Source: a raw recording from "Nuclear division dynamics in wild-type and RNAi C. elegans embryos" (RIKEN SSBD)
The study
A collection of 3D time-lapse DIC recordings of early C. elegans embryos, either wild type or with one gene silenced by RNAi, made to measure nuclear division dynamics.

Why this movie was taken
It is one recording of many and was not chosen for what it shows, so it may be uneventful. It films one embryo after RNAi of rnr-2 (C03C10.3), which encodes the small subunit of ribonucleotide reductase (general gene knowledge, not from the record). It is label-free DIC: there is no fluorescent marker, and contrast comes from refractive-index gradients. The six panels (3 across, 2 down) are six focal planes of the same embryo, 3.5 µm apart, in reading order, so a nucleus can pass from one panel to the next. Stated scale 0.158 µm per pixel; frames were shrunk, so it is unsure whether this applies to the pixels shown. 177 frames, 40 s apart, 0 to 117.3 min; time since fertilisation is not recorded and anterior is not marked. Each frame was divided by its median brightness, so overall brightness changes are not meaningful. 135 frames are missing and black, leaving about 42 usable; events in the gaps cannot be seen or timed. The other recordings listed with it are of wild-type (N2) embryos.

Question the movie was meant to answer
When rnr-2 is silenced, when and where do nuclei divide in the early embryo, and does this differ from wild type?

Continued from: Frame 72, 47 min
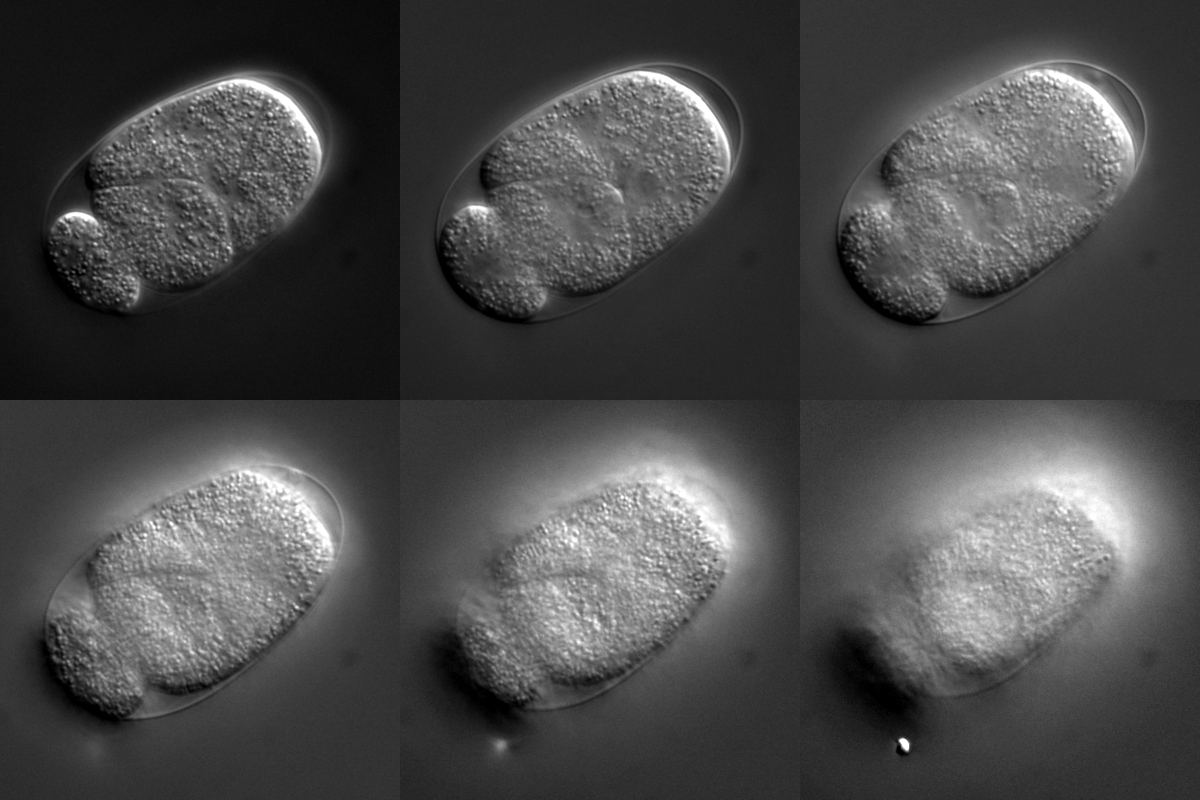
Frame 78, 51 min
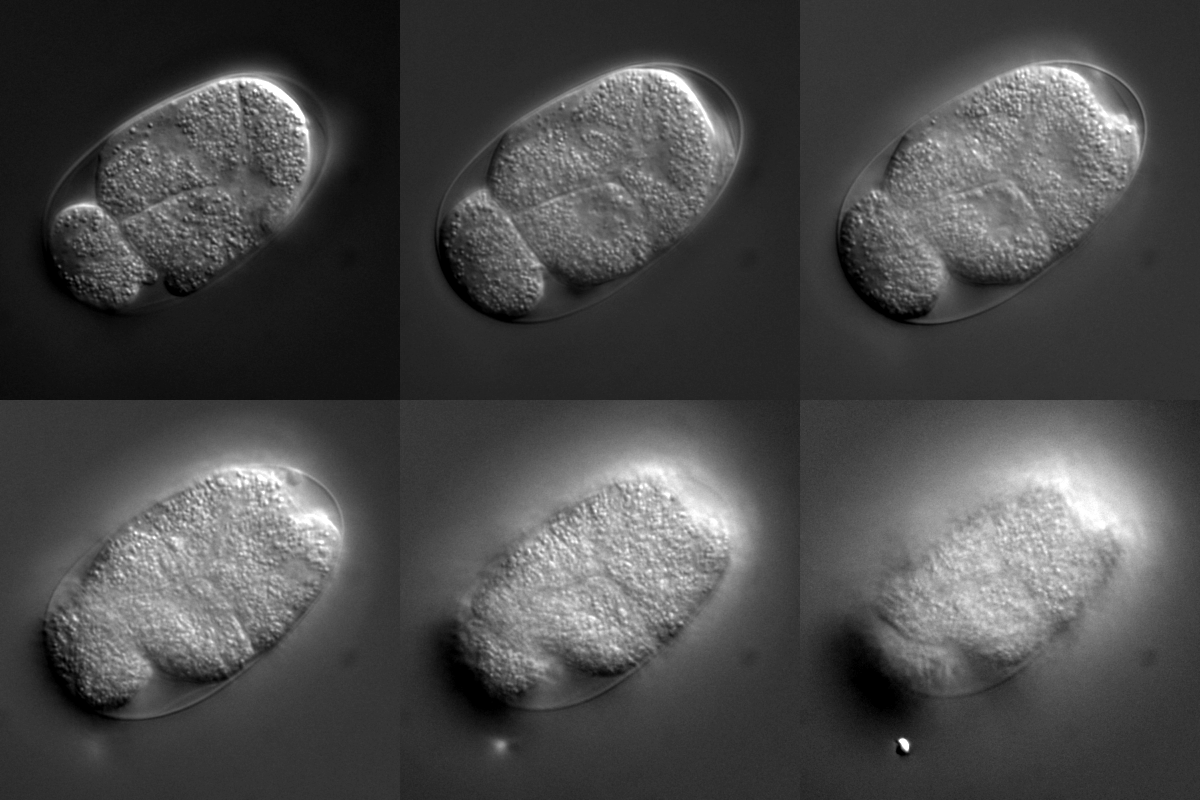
P1 has completed, or nearly completed, its unequal cleavage. The broad clear connection between P2 and EMS at 47 min has been replaced by 49 min by a continuous boundary in the first three planes, and it persists at 51 min. EMS relaxes against AB, their curved contact becoming straighter. It keeps a rounded clear patch in the second and third planes, perhaps a nucleus re-forming or still a centrosomal zone, while P2 shows no distinct nucleus.

AB's daughters remain only partly separated in view. Their border is a faint step in the first plane at 49 min and a clear straight line there by 51 min, running inward from the outer surface. It does not clearly continue deeper, so the partition may be partial or tilted. The notch and small projection that appear at the anterior pole by 49 min suggest local cortical contraction or blebbing, or the polar body pressing there.

A deep furrow that stalls while P1's closes could reflect chromatin caught in AB's midzone, but no bridge is resolved and out-of-focus membrane is as likely.

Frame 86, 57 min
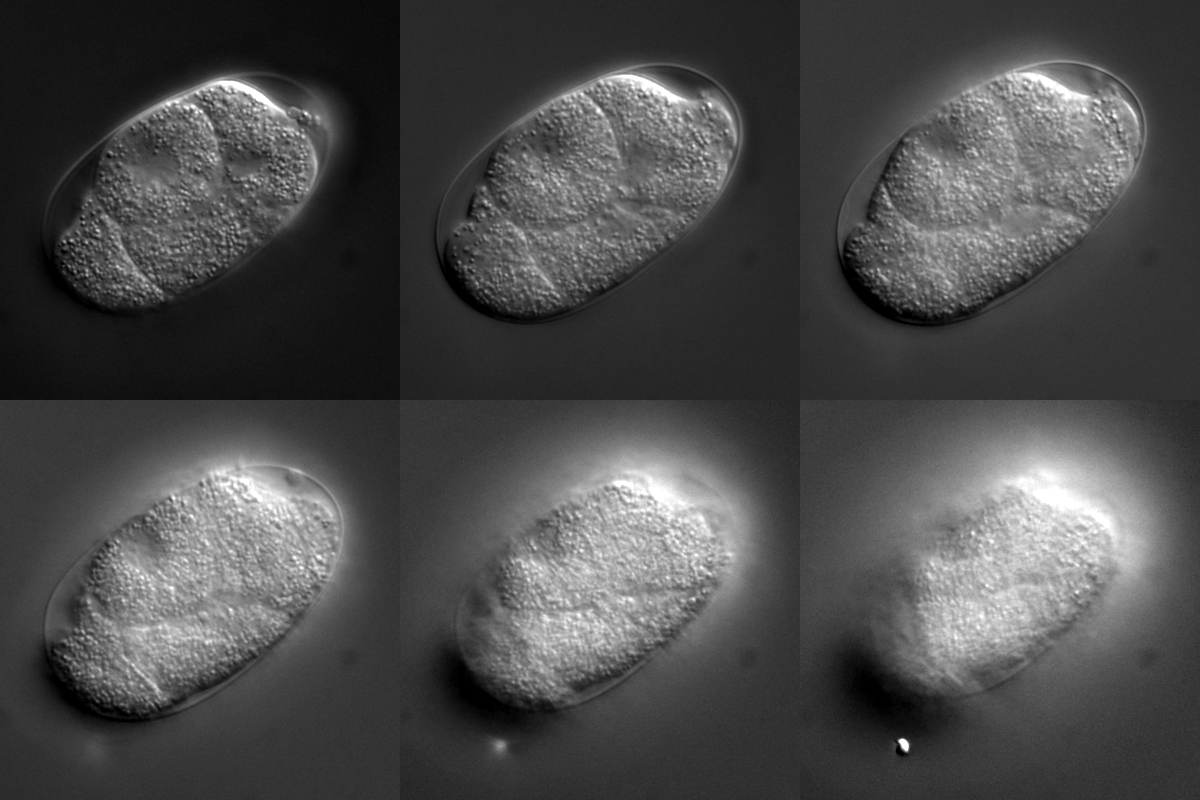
AB now looks partitioned into two cells, so the embryo has probably reached the four-cell stage. The border, clear in the first plane at 51 min and in the second by 52 min, is by 57 min a curved border reaching from the outer surface to the EMS contact in the first two planes, and more faintly in the third. A tilted, slowly deepening partition probably closed in the gap, although re-furrowing of its deeper part remains possible. The names ABa and ABp can stand.

EMS spreads beneath both AB daughters, and P2 flattens against EMS and ABp, closing the cleft between P2 and EMS. Post-mitotic softening, adhesion and shell confinement probably drive this compaction into a roughly wild-type arrangement.

ABp contains a broad, ill-defined clear zone and ABa a smaller irregular one, while EMS has lost its distinct patch. No crisp nucleus is resolved in any cell, whereas wild-type four-cell embryos show a round nucleus in each. Cytokinesis and polarity therefore seem to outlast normal nuclear organisation, consistent with poorly replicated or missegregated DNA but not proof of it.

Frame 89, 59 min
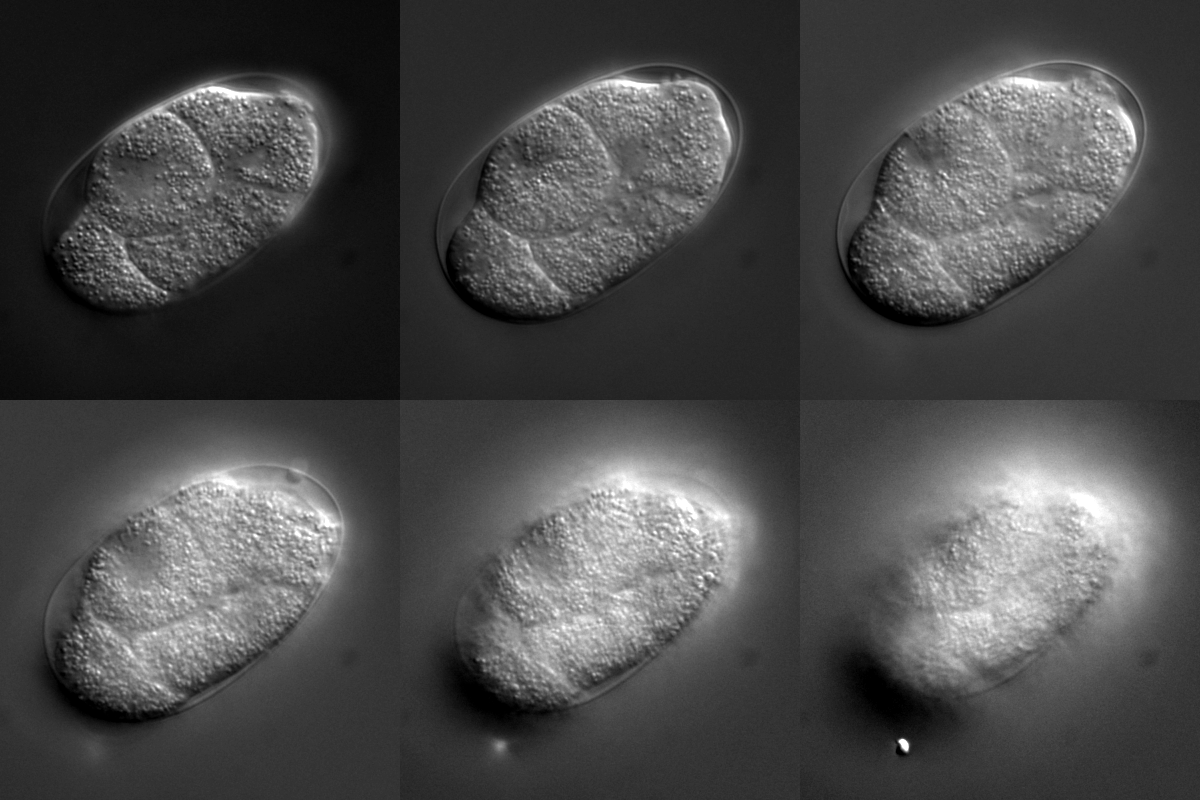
ABp is rounding up, which probably means its cortex is stiffening as it enters or prepares for mitosis. Between 57 and 59 min its border with ABa becomes a sharper, fuller arc, and its ragged posterior margin smooths as it draws back from the shell. The cell borders now meet at a clear junction between ABp, P2 and EMS, strengthening the four-cell reading and making complete failure of AB's cleavage unlikely.

ABa changes differently: its anterior end becomes broad and blunt, and the earlier indentation beside it flattens. That could be its own cortical tension or displacement by the rounding ABp. P2 and EMS change little.

ABp keeps a diffuse clear area and ABa a small one near their shared border, but neither has a crisp nucleus, spindle or furrow, so mitosis is inferred from shape alone. AB's furrow began between 40 and 45 min, so this rounding comes 13-19 min later; wild-type AB daughters furrow after about 14-15 min. The cycle is therefore not arrested, but a delay of several minutes cannot be excluded, and interphase tension remains possible.

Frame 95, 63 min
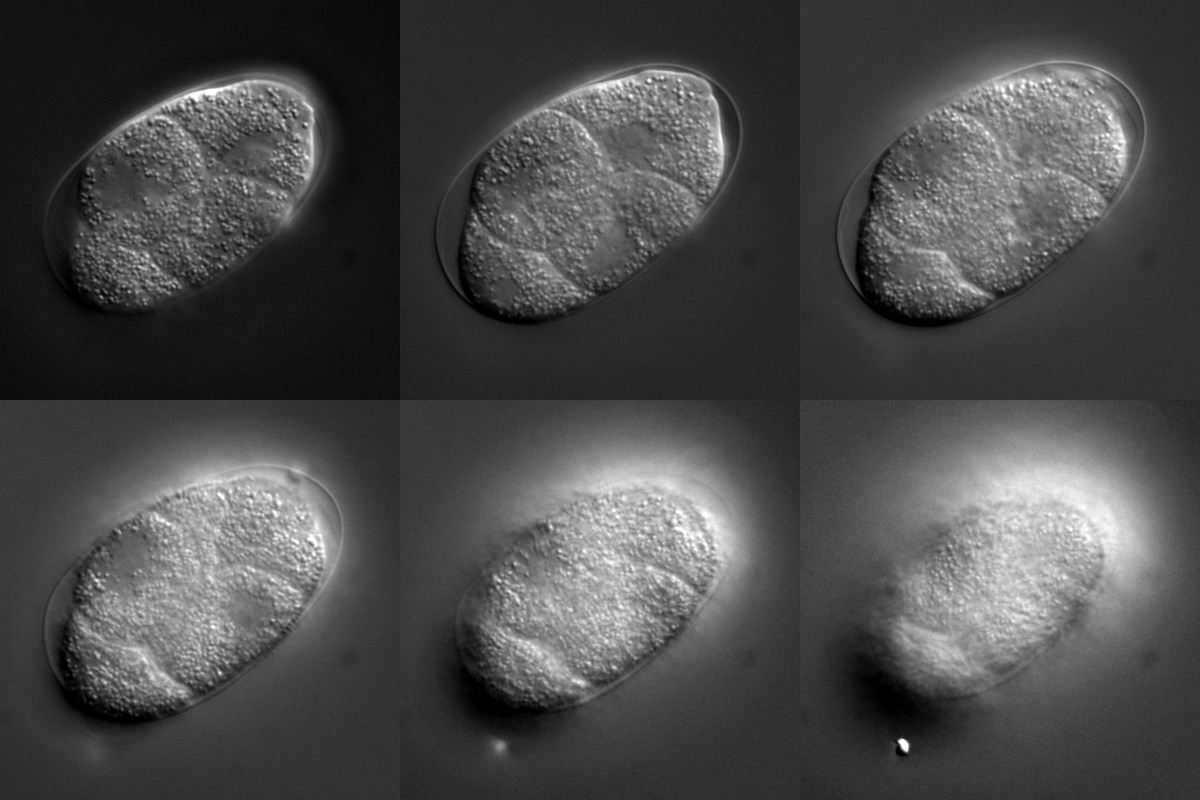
EMS is probably rounding and tightening against ABa. At 59 min their faint border sloped beneath ABa toward the anterior pole; by 63 min a sharp border, convex toward ABa, curves down to the ventral surface through planes two to five. The cell below it holds a diffuse clear zone, best seen in the third plane. Rising cortical tension as EMS nears mitosis could produce this, with ABa spreading into the space. Alternatively, ABa has divided in the gap and this is one daughter; no furrow caught in progress separates the readings.

ABp has lost its full arc, and its border with EMS is now hard to follow, so my 59 min inference of mitotic rounding is neither confirmed nor followed by a visible furrow. A tilted contact could hide that border, as could a partition failing.

P2 stays undivided, with a faint clear patch. Diffuse zones without crisp nuclear rims persist throughout, still suggesting disturbed nuclei but not proving replication failure.

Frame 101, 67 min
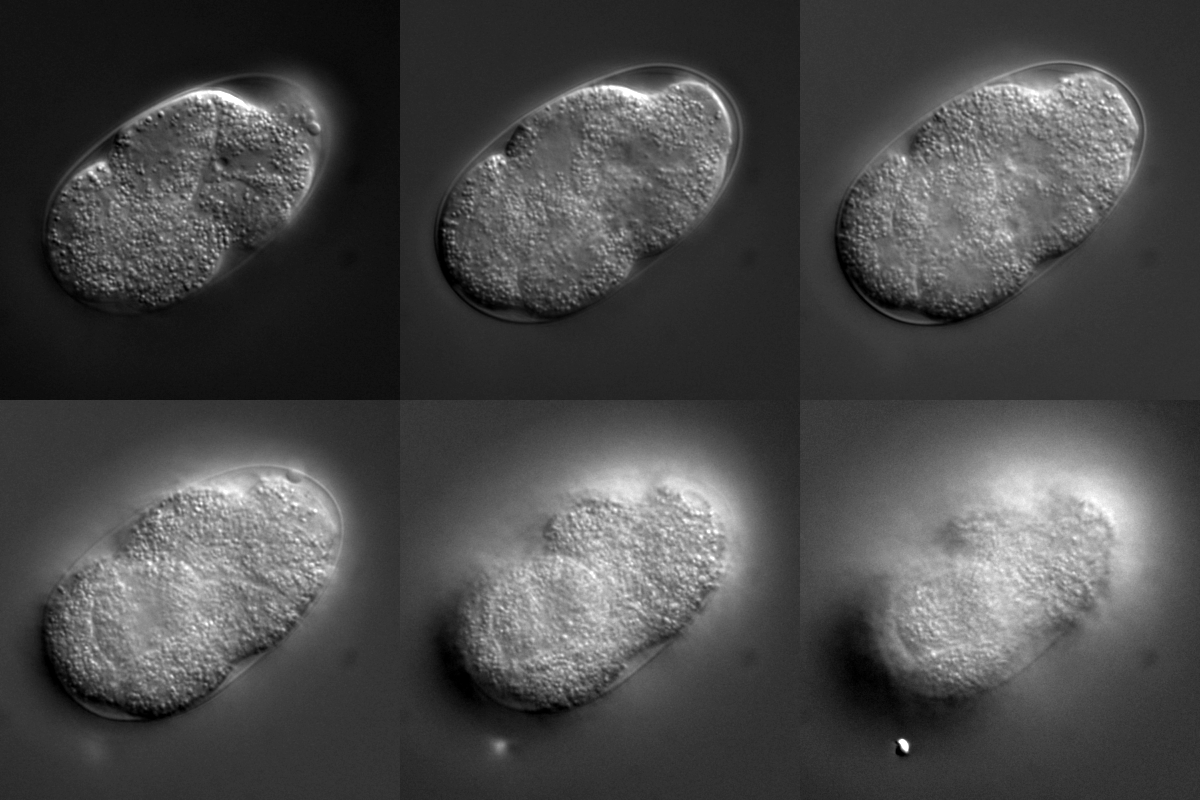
The embryo has undergone a whole-embryo contraction and rearrangement, probably because several cells raised cortical tension around mitosis. By 67 min deep notches cut the dorsal surface on both sides of a central bulge, and a ventral cleft separates a broad posterior mass from the anterior cells. That mass has moved into the space at the posterior pole. A straight border descends from the dorsal crest in the first plane, but it does not continue clearly through the deeper ones; it may be the ABa/ABp contact straightened by the contraction.

The crisp arcs that outlined P2 and EMS at 63 min have weakened, but a border still cuts off the posterior cell in the second and third planes, so P2's partition probably survives. Faint curved borders inside the mass in the third to fifth planes suggest that a rounding neighbour presses into a flattened P2. Exact cell number is uncertain. Notches may be cleavage furrows, but simple gaps between rounded cells would look similar.

Clear zones persist without distinct nuclear rims. The embryo therefore keeps contracting despite apparently disturbed nuclei; this fits, without proving, cell cycling with damaged DNA.

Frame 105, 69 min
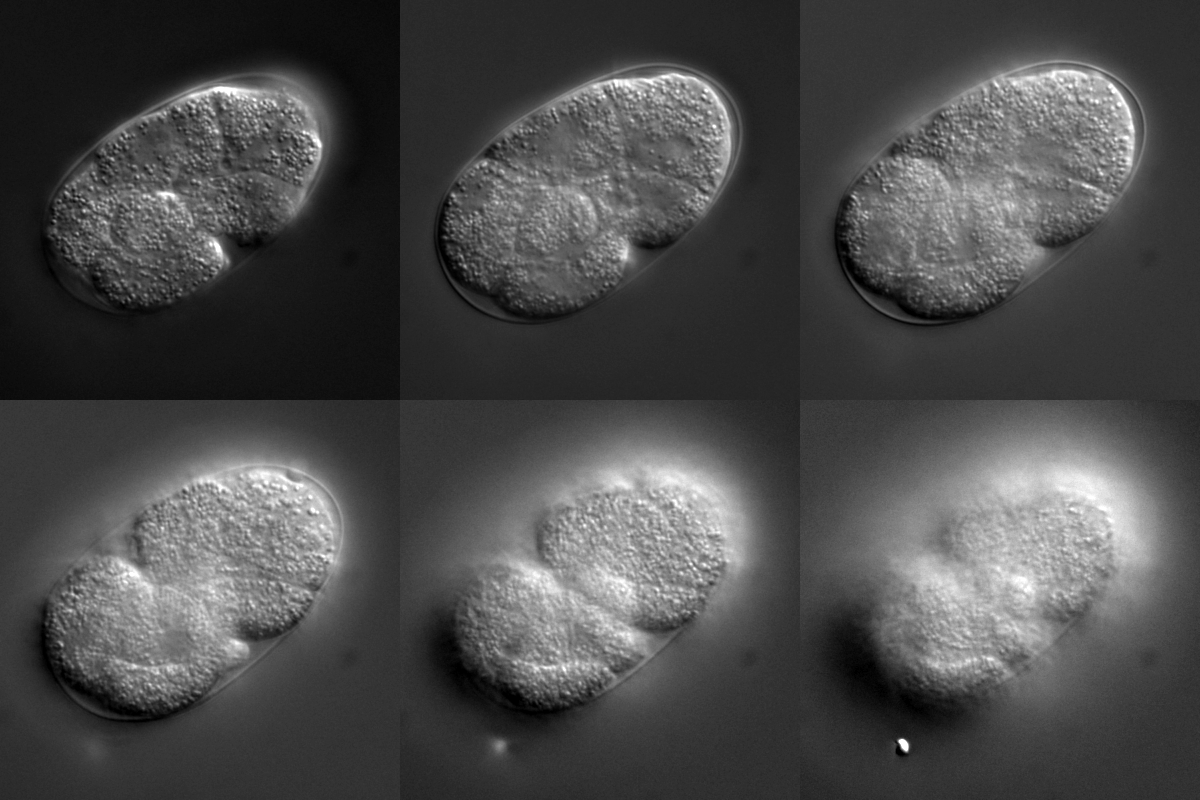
The embryo's cells become more distinct while tension stays high in the posterior group. The straight border below the dorsal crest, confined to the first plane at 67 min, now continues into the second, and a curved border separates a more ventral anterior cell, much as at 63 min. The dorsal surface smooths in the upper planes, as expected when cells relax and flatten together. These are probably AB descendants and a neighbour, but the straight border could simply be the ABa/ABp contact coming into view. A new anterior cleavage is therefore not established.

Tension rises around the posterior group. Its ventral cleft deepens in the upper planes, while dorsal and ventral clefts pinch toward each other in the fourth and fifth. A rounded body with a sharp margin lies in the first two planes; it is granular, so it is more likely a cell or lobe than a nucleus. A ventral cell now sits beside it, set off by a posterior-ventral notch. EMS may be cleaving, although rounding neighbours could look similar.

No crisp nuclei reappear, so cortical division still seems to outpace nuclear recovery; unreplicated DNA remains only a plausible cause.

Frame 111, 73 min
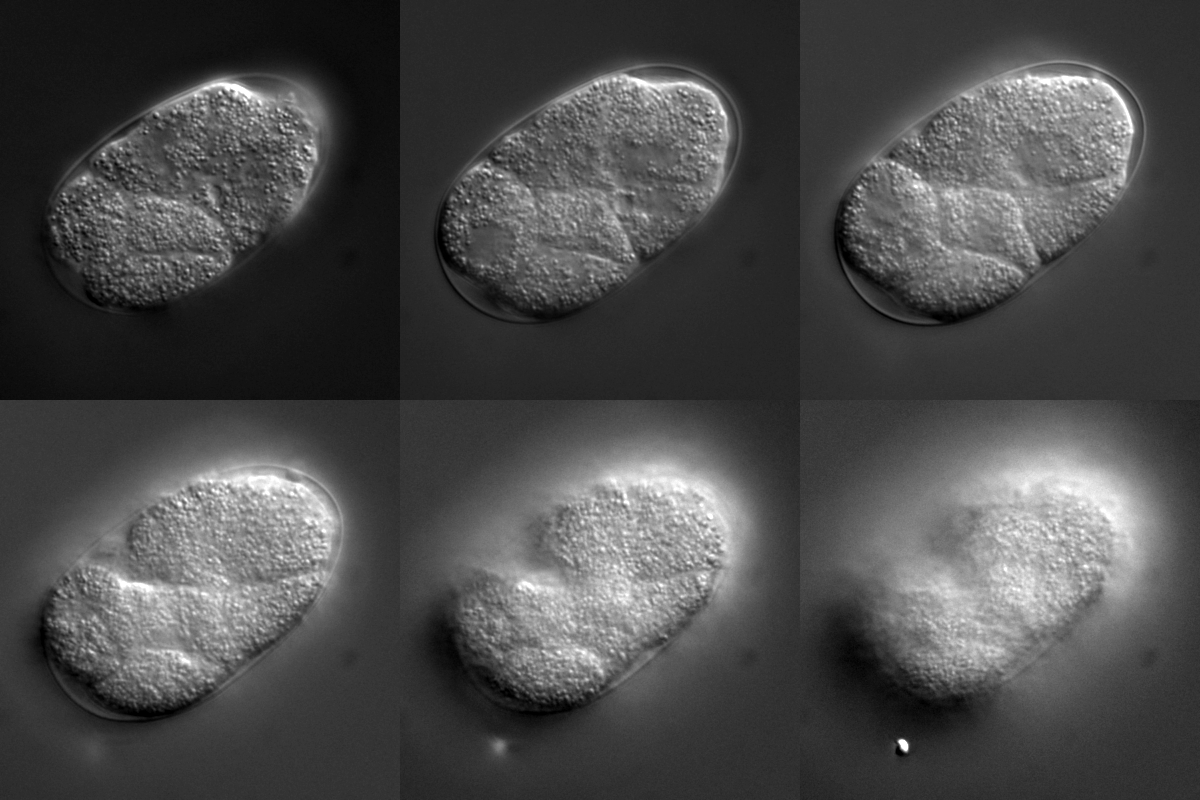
The embryo is relaxing from its contracted state and compacting into a sheet of adhering cells, probably as several leave mitosis together. By 72 min the ventral cleft has largely closed in the upper planes and the anterior and posterior masses spread along each other. The rounded body of 69 min is replaced by an angular central cell, bordered in the third plane by posterior, ventral, anterior-ventral and dorsal neighbours. These borders persist at 73 min. Falling cortical tension, with adhesion inside the shell, would turn round contacts into such straight ones.

At least five cells now seem present, and separation of the central and ventral cells fits an EMS cleavage, although their lineage is uncertain. The dorsal-crest border has faded from the first plane and leaves at most a faint seam in the second, so that contact has tilted, flattened or partly regressed.

Diffuse clear zones remain in the posterior and anterior cells without crisp rims. Surface remodelling therefore still proceeds without visible nuclear recovery, consistent with replication damage but not proof of it.

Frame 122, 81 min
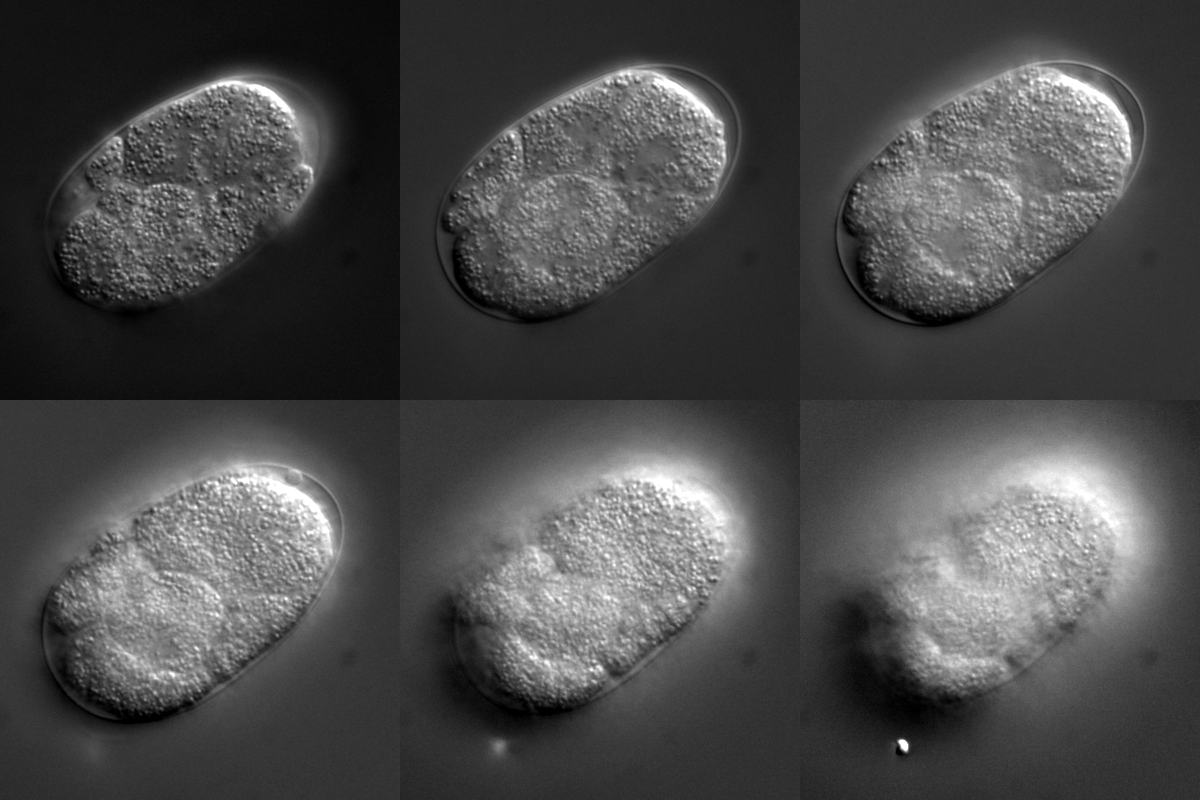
The central cell has rounded up, probably because its cortex stiffened as it entered mitosis. At 76 min it was still angular, with straight, sharp borders; by 81 min it is a near-circular body through the second to fourth planes, with a smoother interior ringed by yolk granules. It is far too large for a normal nucleus, so the smooth interior is more likely a spindle or centrosomal zone, although no spindle is resolved. Its posterior and ventral neighbours now curve around it, and their borders with one another have become hard to follow.

The posterior cell first drew back, sharpening the dorsal cleft at 76 min; by 81 min this cleft is largely filled. A small dorsal-posterior lobe, edged by a clear border in the first two planes, and small bulges at the posterior and anterior-ventral surfaces could be small cells, blebs or cytoplasmic fragments. Crisp nuclei remain absent, so cortical cycling probably continues despite disturbed nuclei, with replication damage plausible but unproven.

